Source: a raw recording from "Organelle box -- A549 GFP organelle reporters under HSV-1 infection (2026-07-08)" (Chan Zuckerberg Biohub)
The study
Live A549 human lung adenocarcinoma cells, each well carrying one GFP-tagged organelle marker, are left uninfected or given mCherry-tagged herpes simplex virus 1 (HSV-1) at MOI 3 and imaged on a spinning-disk confocal.

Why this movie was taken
It is one of 32 infected fields filmed with this marker (wells B3, C3), alongside 18 uninfected control fields (wells A3, D3). This one is from infected well C3; nobody chose it for what it shows. Four panels show the same field: top left, GFP-tagged TOMM70 (mitochondrial outer membrane), a maximum projection that may not span the cells' whole depth; top right, label-free phase, one plane; bottom left, the virus's mCherry, which fills infected cells, one plane; bottom right, Hoechst (DNA), one plane. Seven frames, at 0, 3, 6, 9, 12, 15 and 18 h after virus was added; 0.351 µm per pixel. Fluorescence is shown with gamma 0.7 and fixed contrast, and the brightest parts can saturate. Bleaching, drift and focus are not corrected. Cells can move, divide or detach unseen between frames, and fields of one well may overlap.

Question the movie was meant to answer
Over 18 h after virus is added, what happens, if anything, to the mitochondrial marker, cell shape, viral mCherry signal and nuclear DNA stain, and when?

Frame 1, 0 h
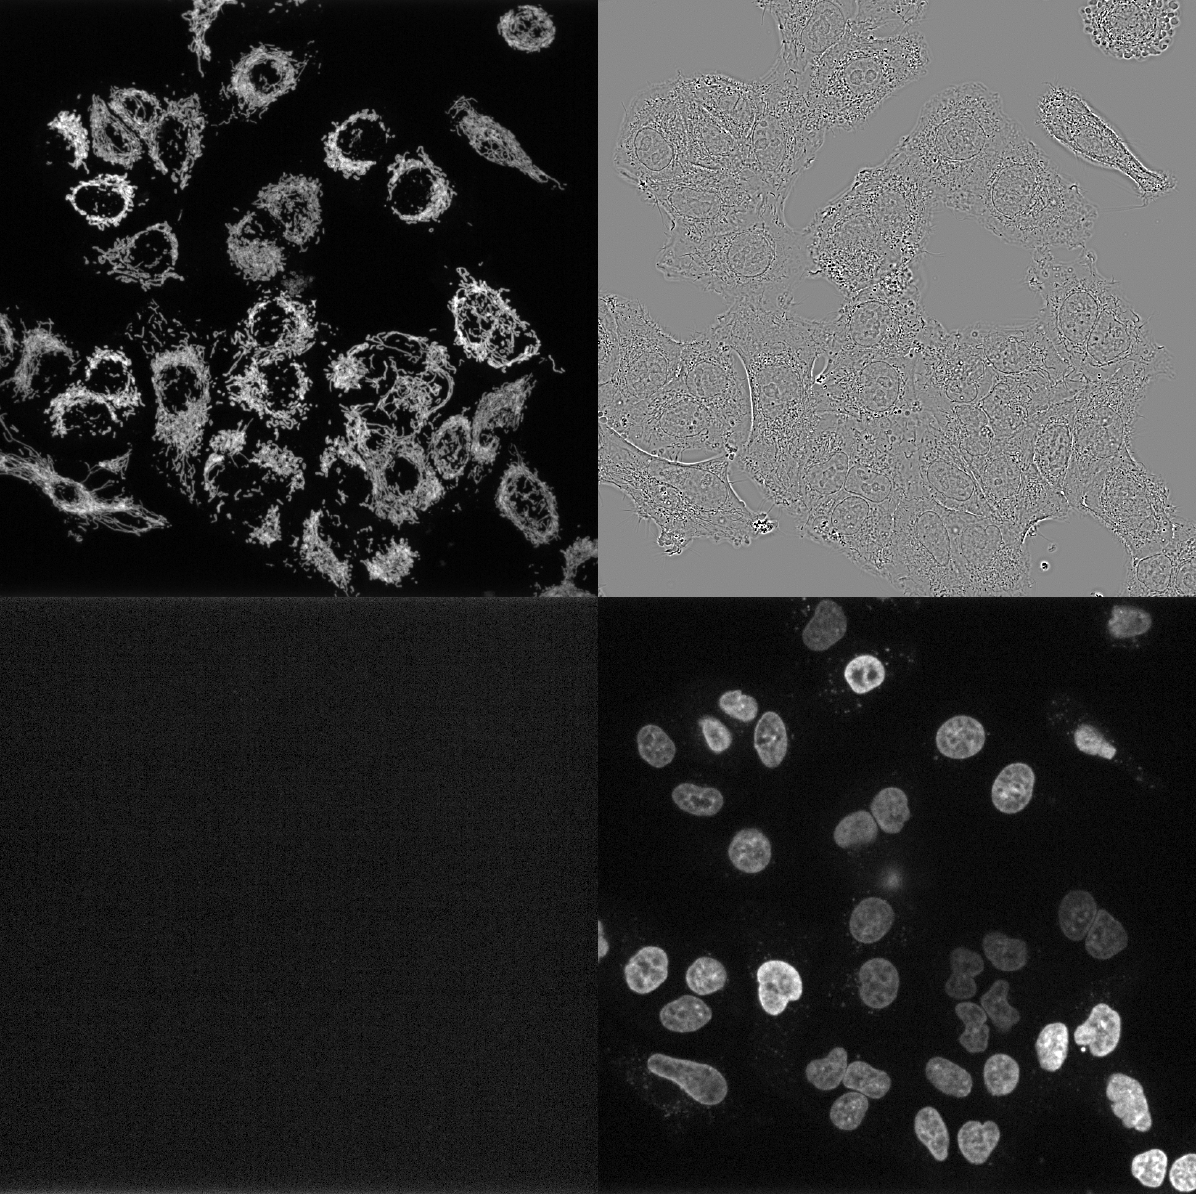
These A549 lung epithelial cells have just met HSV-1 and still look uninfected, giving the baseline for what follows. TOMM70, a receptor on the mitochondrial outer membrane that helps import proteins made in the cytosol, outlines mitochondria here as threads and short tubules. They crowd around the nucleus and thin toward the cell edge, a layout that in other cells depends on microtubule motors and on balanced fusion and fission. Networks already differ between cells, from long looping filaments to short pieces, so fragmentation in one cell later will not by itself indicate infection.

Most cells are flat, spread and joined in islands with open gaps. One cell at the margin is rounded with a knobbly surface and another is narrow and refractile, so some rounding predates any viral effect. Hoechst shows mostly smooth oval nuclei with textured chromatin and dark nucleolar gaps; their brightness varies, perhaps through DNA content, compaction or dye uptake.

No mCherry rises above background, as expected before viral genes are expressed, but this cannot show which cells have taken up virus. HSV-1 is known to deliver its genome to the nucleus, transcribe and replicate there, and remodel chromatin and cytoskeleton. The experiment asks when mitochondria, shape and DNA change relative to viral expression.

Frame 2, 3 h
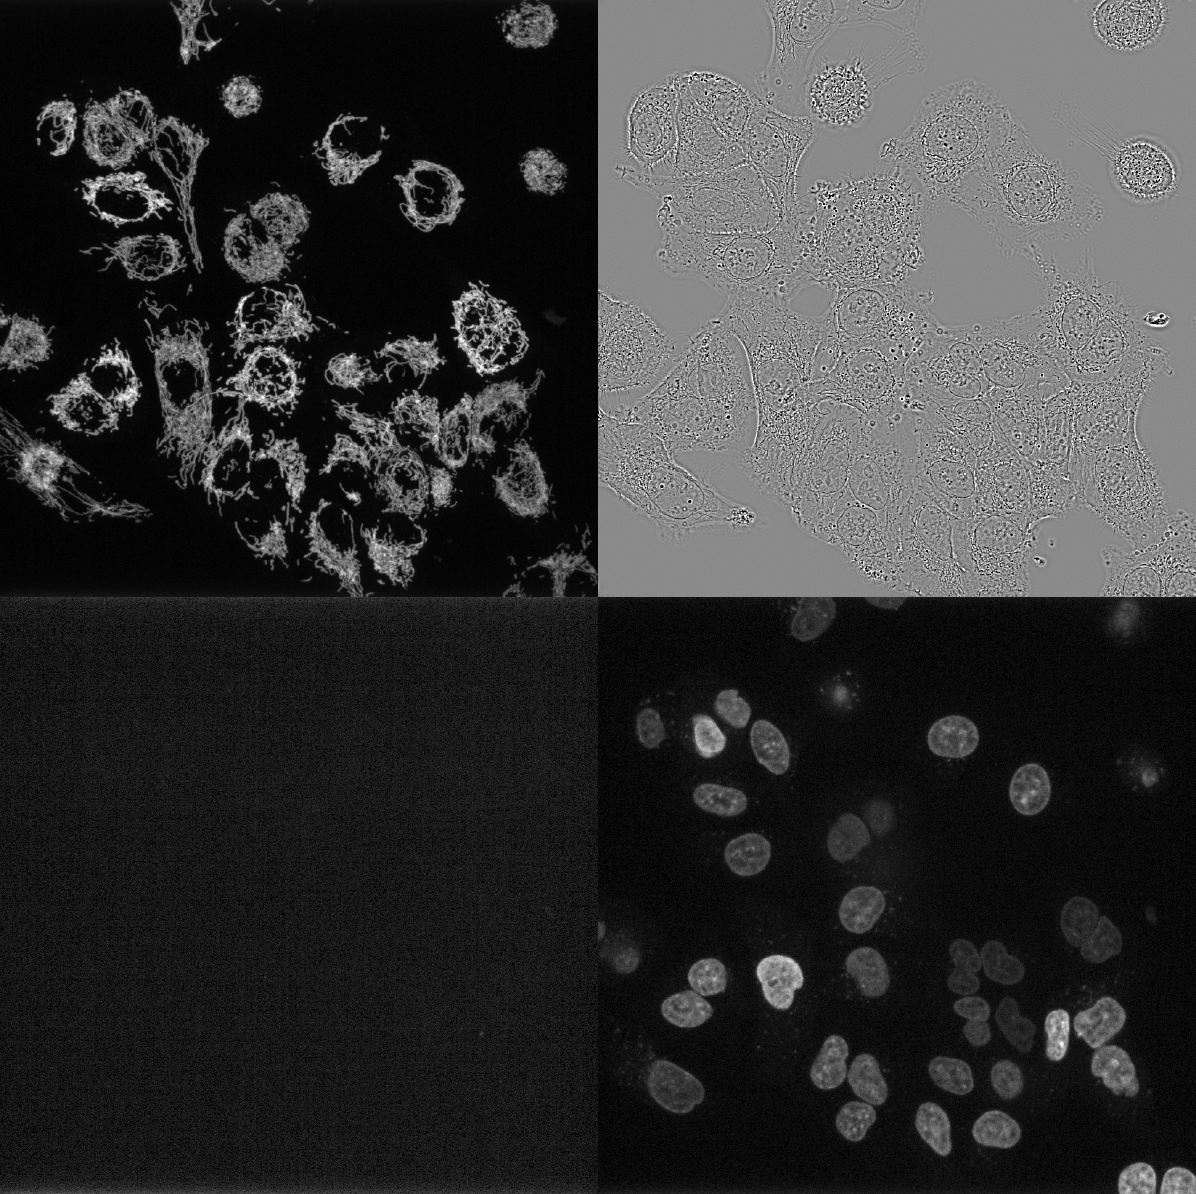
By 3 h the cells show no detectable mCherry, so any infection is still below what this reporter can show. HSV-1's immediate-early and early genes are typically active by now in other work, so a dark cell is not necessarily uninfected.

Mitochondria have rearranged rather than broken down. Several cells that held short TOMM70-positive pieces now carry longer, looping tubules around the nucleus, including the pair beside the large gap, and free mitochondrial ends across the field fall by about 15%. This suggests fusion outpacing fission. Three uninfected fields show no comparable drop over the same interval, which weakens recovery from handling as the cause, and HSV-1 lengthens mitochondria by 4–8 h in other cells (PMC11045090); an early viral effect is therefore plausible.

Two cells have pulled in their edges. A spread cell at the top and the narrow refractile cell have probably become the two spheres trailing retraction fibres, with mitochondria packed into compact balls. Their Hoechst is blurred, probably because rounding lifted the DNA out of the plane, so mitosis and loss of adhesion cannot be separated. Most neighbours stay spread, with oval, textured nuclei.

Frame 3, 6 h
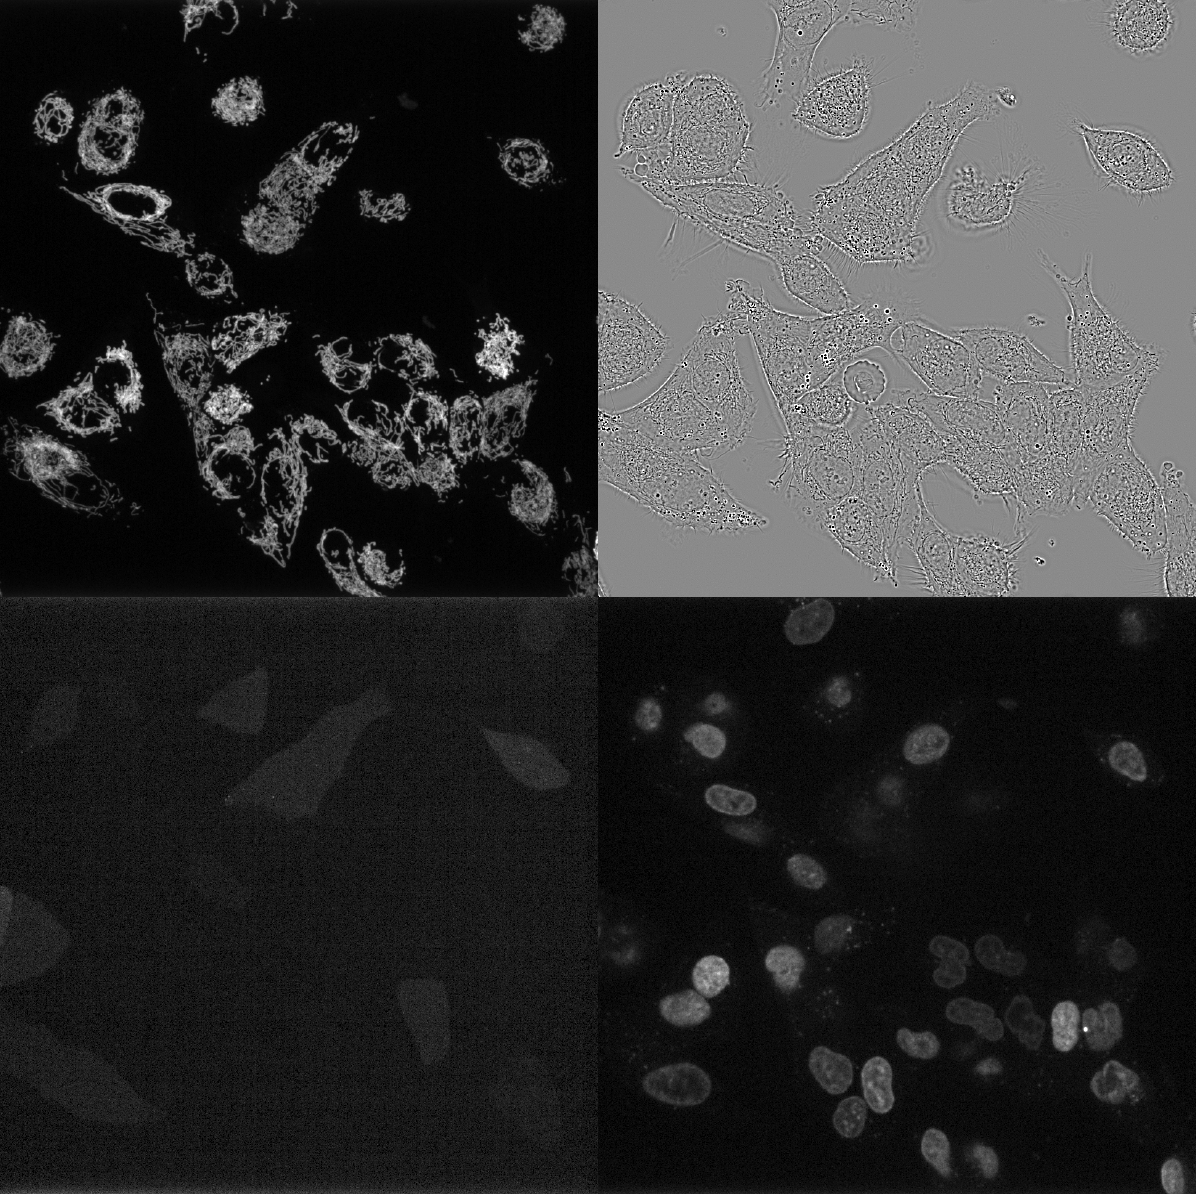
Viral gene expression has now become detectable: a faint, even mCherry signal fills about a dozen cells, both in the islands and among the separate cells, while others stay dark. This patchiness could reflect viral dose or how quickly each cell begins expression, so dark cells may still be infected.

Two cells appear to have merged. The two-nucleus cell has drawn out into a tapered shape whose narrow end now holds the nucleus and mitochondria of one of the pair beside the gap. mCherry fills this outline evenly and phase shows no border, although the mitochondria still lie in separate clusters. Fusion driven by viral glycoproteins is known for HSV-1 (PMC8472851) and is the likeliest reading, but tight overlap remains possible.

The two cells rounded at 3 h have partly re-spread, each with one nucleus and with mCherry, so their rounding was reversible. Meanwhile island edges contract and gaps open: cells cover roughly a tenth less area than at 3 h, while uninfected fields keep filling in. The other gap cell has rounded on retraction fibres without clear mCherry.

TOMM70 still marks tubules in positive cells. Most nuclei remain textured or blurred, but one mCherry-positive cell already has clumped DNA around a dark pocket.

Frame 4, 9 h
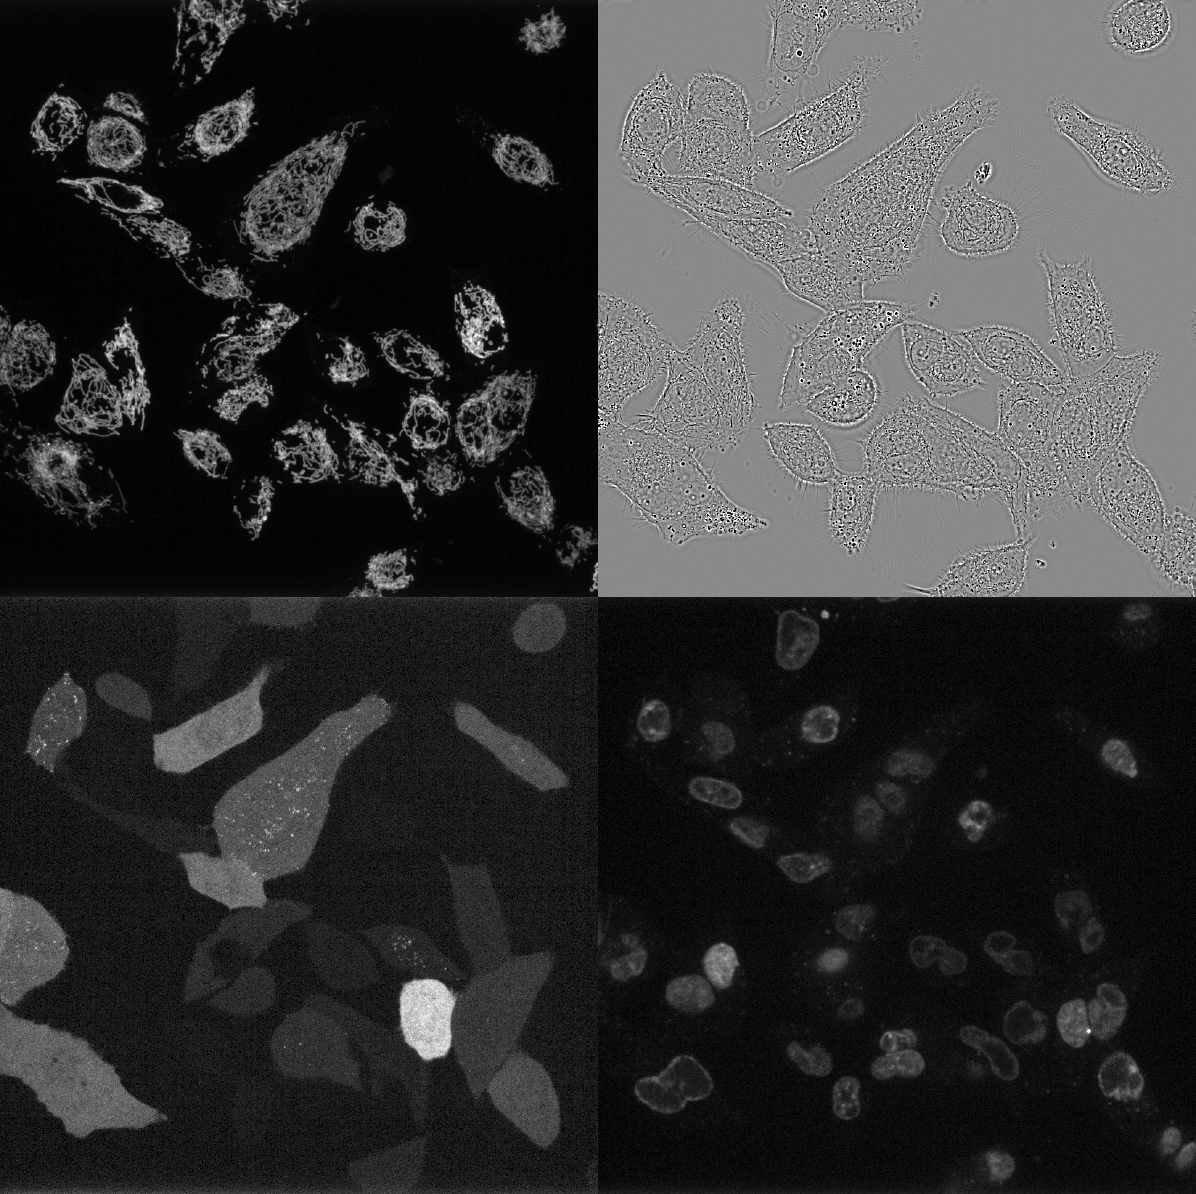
Viral expression has accelerated sharply: most cells now carry mCherry, and many that were dark at 6 h are dimly positive, so darkness then often meant delay rather than escape. The cell that outpaces all others was already faintly positive at 6 h, so early differences are being amplified. Some cells also contain mCherry puncta, possibly aggregates, vesicles or viral assemblies.

Cytoplasm is now probably shared between more cells. The tapered cell's three nuclei sit in one continuous TOMM70 network, and two neighbours beside the brightest cell, separated by a phase border at 6 h, now share one even mCherry outline with their networks touching. Both fit virus-driven fusion.

Chromatin is reorganising. The large, strongly positive cell at the left edge has gone from an oval nucleus to a notched one with a Hoechst-rich rim and darker interior, probably as replication compartments push host chromatin outward (PMC6832731). The dark, partly re-spread cell beside the tapered one already has coarse Hoechst clumps around dark pockets, so reporter level is an imperfect guide, although two other dark cells stay evenly stained.

TOMM70 still marks long tubules. A compact, blurred nucleus lies within an mCherry-free hole in one positive cell, perhaps a dark neighbour piled onto it or engulfed.

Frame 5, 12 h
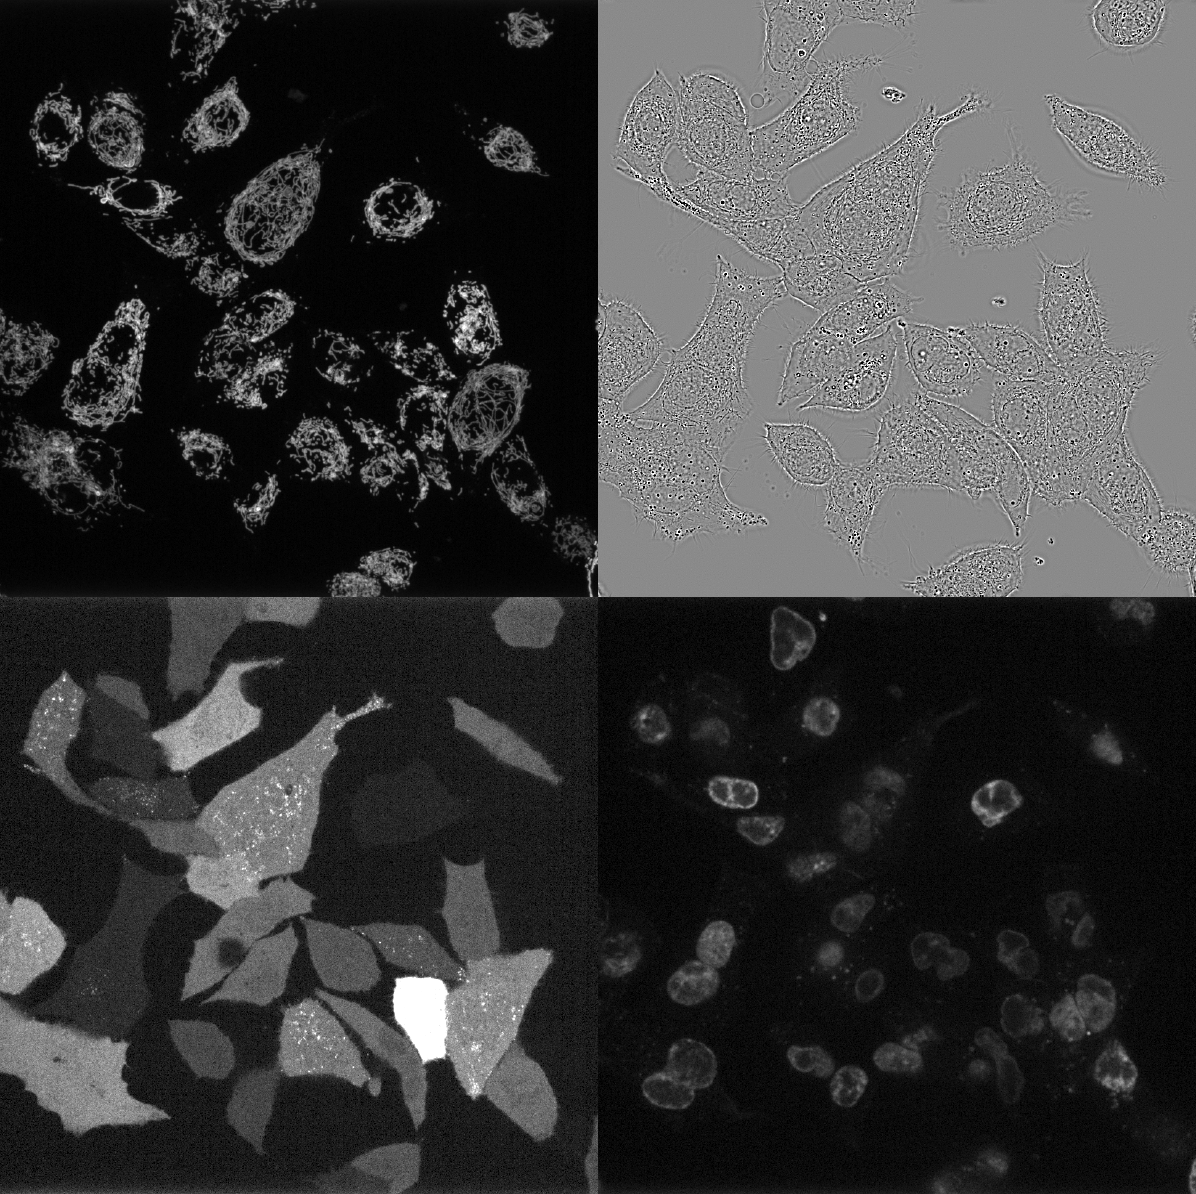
Viral expression is now nearly universal: almost every cell carries mCherry, including several that were dark at 9 h, and the early leader has saturated the display. Puncta have multiplied in the large tapered cell and appeared in its neighbours, so they probably build up as infection progresses, though not in every bright cell.

Chromatin displacement is spreading independently of reporter level. The rounded, dark cell has flattened out and is only barely mCherry-positive, yet the Hoechst clumps it held at 9 h have resolved into a strong rim and strands around dark pockets. A weakly positive cell in the upper-left island shows the same change, which fits growing replication compartments squeezing host DNA outward.

Mitochondria are now diverging between cells. Many, including the brightest, carry shorter TOMM70-positive pieces, while the two large multinucleate cells keep long filaments, now woven into one network each. The left-hand pair, whose reticular and dense networks were distinct at 9 h, also share one network around both nuclei and one even mCherry signal, so they too have probably fused. In the newly flattened cell mitochondria ring the nucleus, and in the tapered cell they have withdrawn from its thinning extension. Cells remain attached, with no obvious lysis.

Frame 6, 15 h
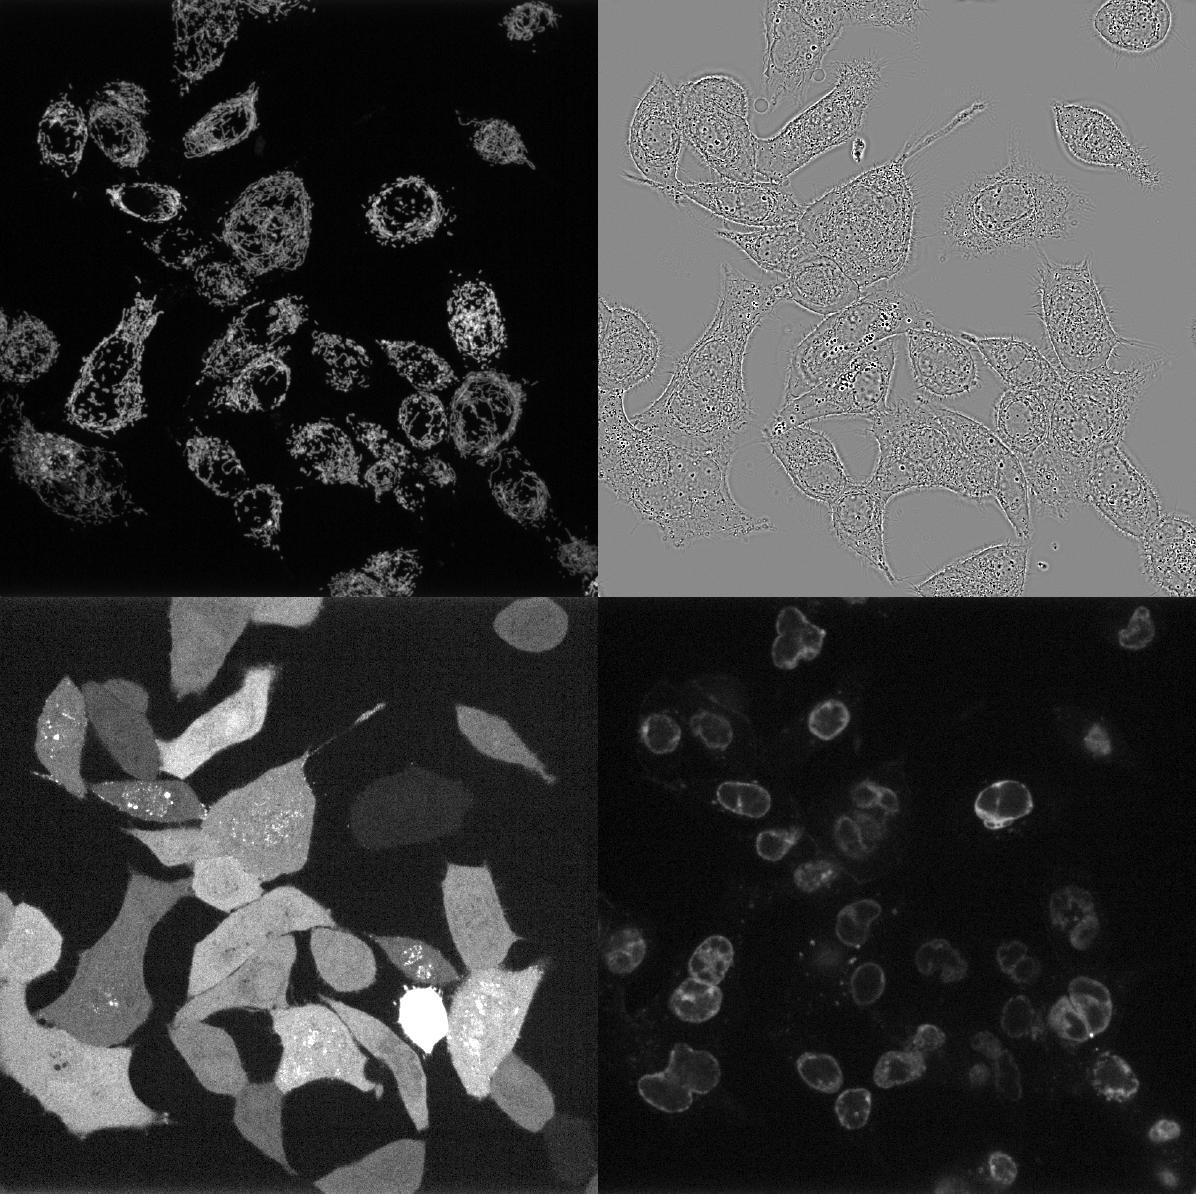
Infection is moving from the spread of viral expression into a later phase of nuclear and cytoplasmic remodelling. mCherry rises further in most cells, and the dim left-hand cell with paired nuclei is catching up, brightening about fivefold. As it does, those nuclei turn from fairly even to rimmed and stranded Hoechst, and rims around darker interiors now mark most in-focus nuclei. The isolated flat cell remains barely positive, yet its nucleus has enlarged by about a third, from roughly 240 to 320 µm², and its internal DNA has thinned, so chromatin displacement, probably by replication compartments, does not require strong reporter signal. HSV-1 enlarges nuclei at a similar stage in other cells (PMC6832731).

mCherry puncta have coarsened into fewer, larger bodies in several cells and gathered near the nuclei in the tapered cell. Fusion or inward transport along microtubules could do this; their identity remains unknown. That cell's extension has thinned to a thread as its body draws in, while the brightest cell has rounded with short spikes, its footprint falling by about a third, which suggests weakening adhesion.

TOMM70-positive mitochondria increasingly ring nuclei, and many spread cells now hold mostly short pieces. The tapered cell and the two-nucleus cell beside the brightest keep long tubules, so shortening is widespread but not universal. Lysis is still absent.

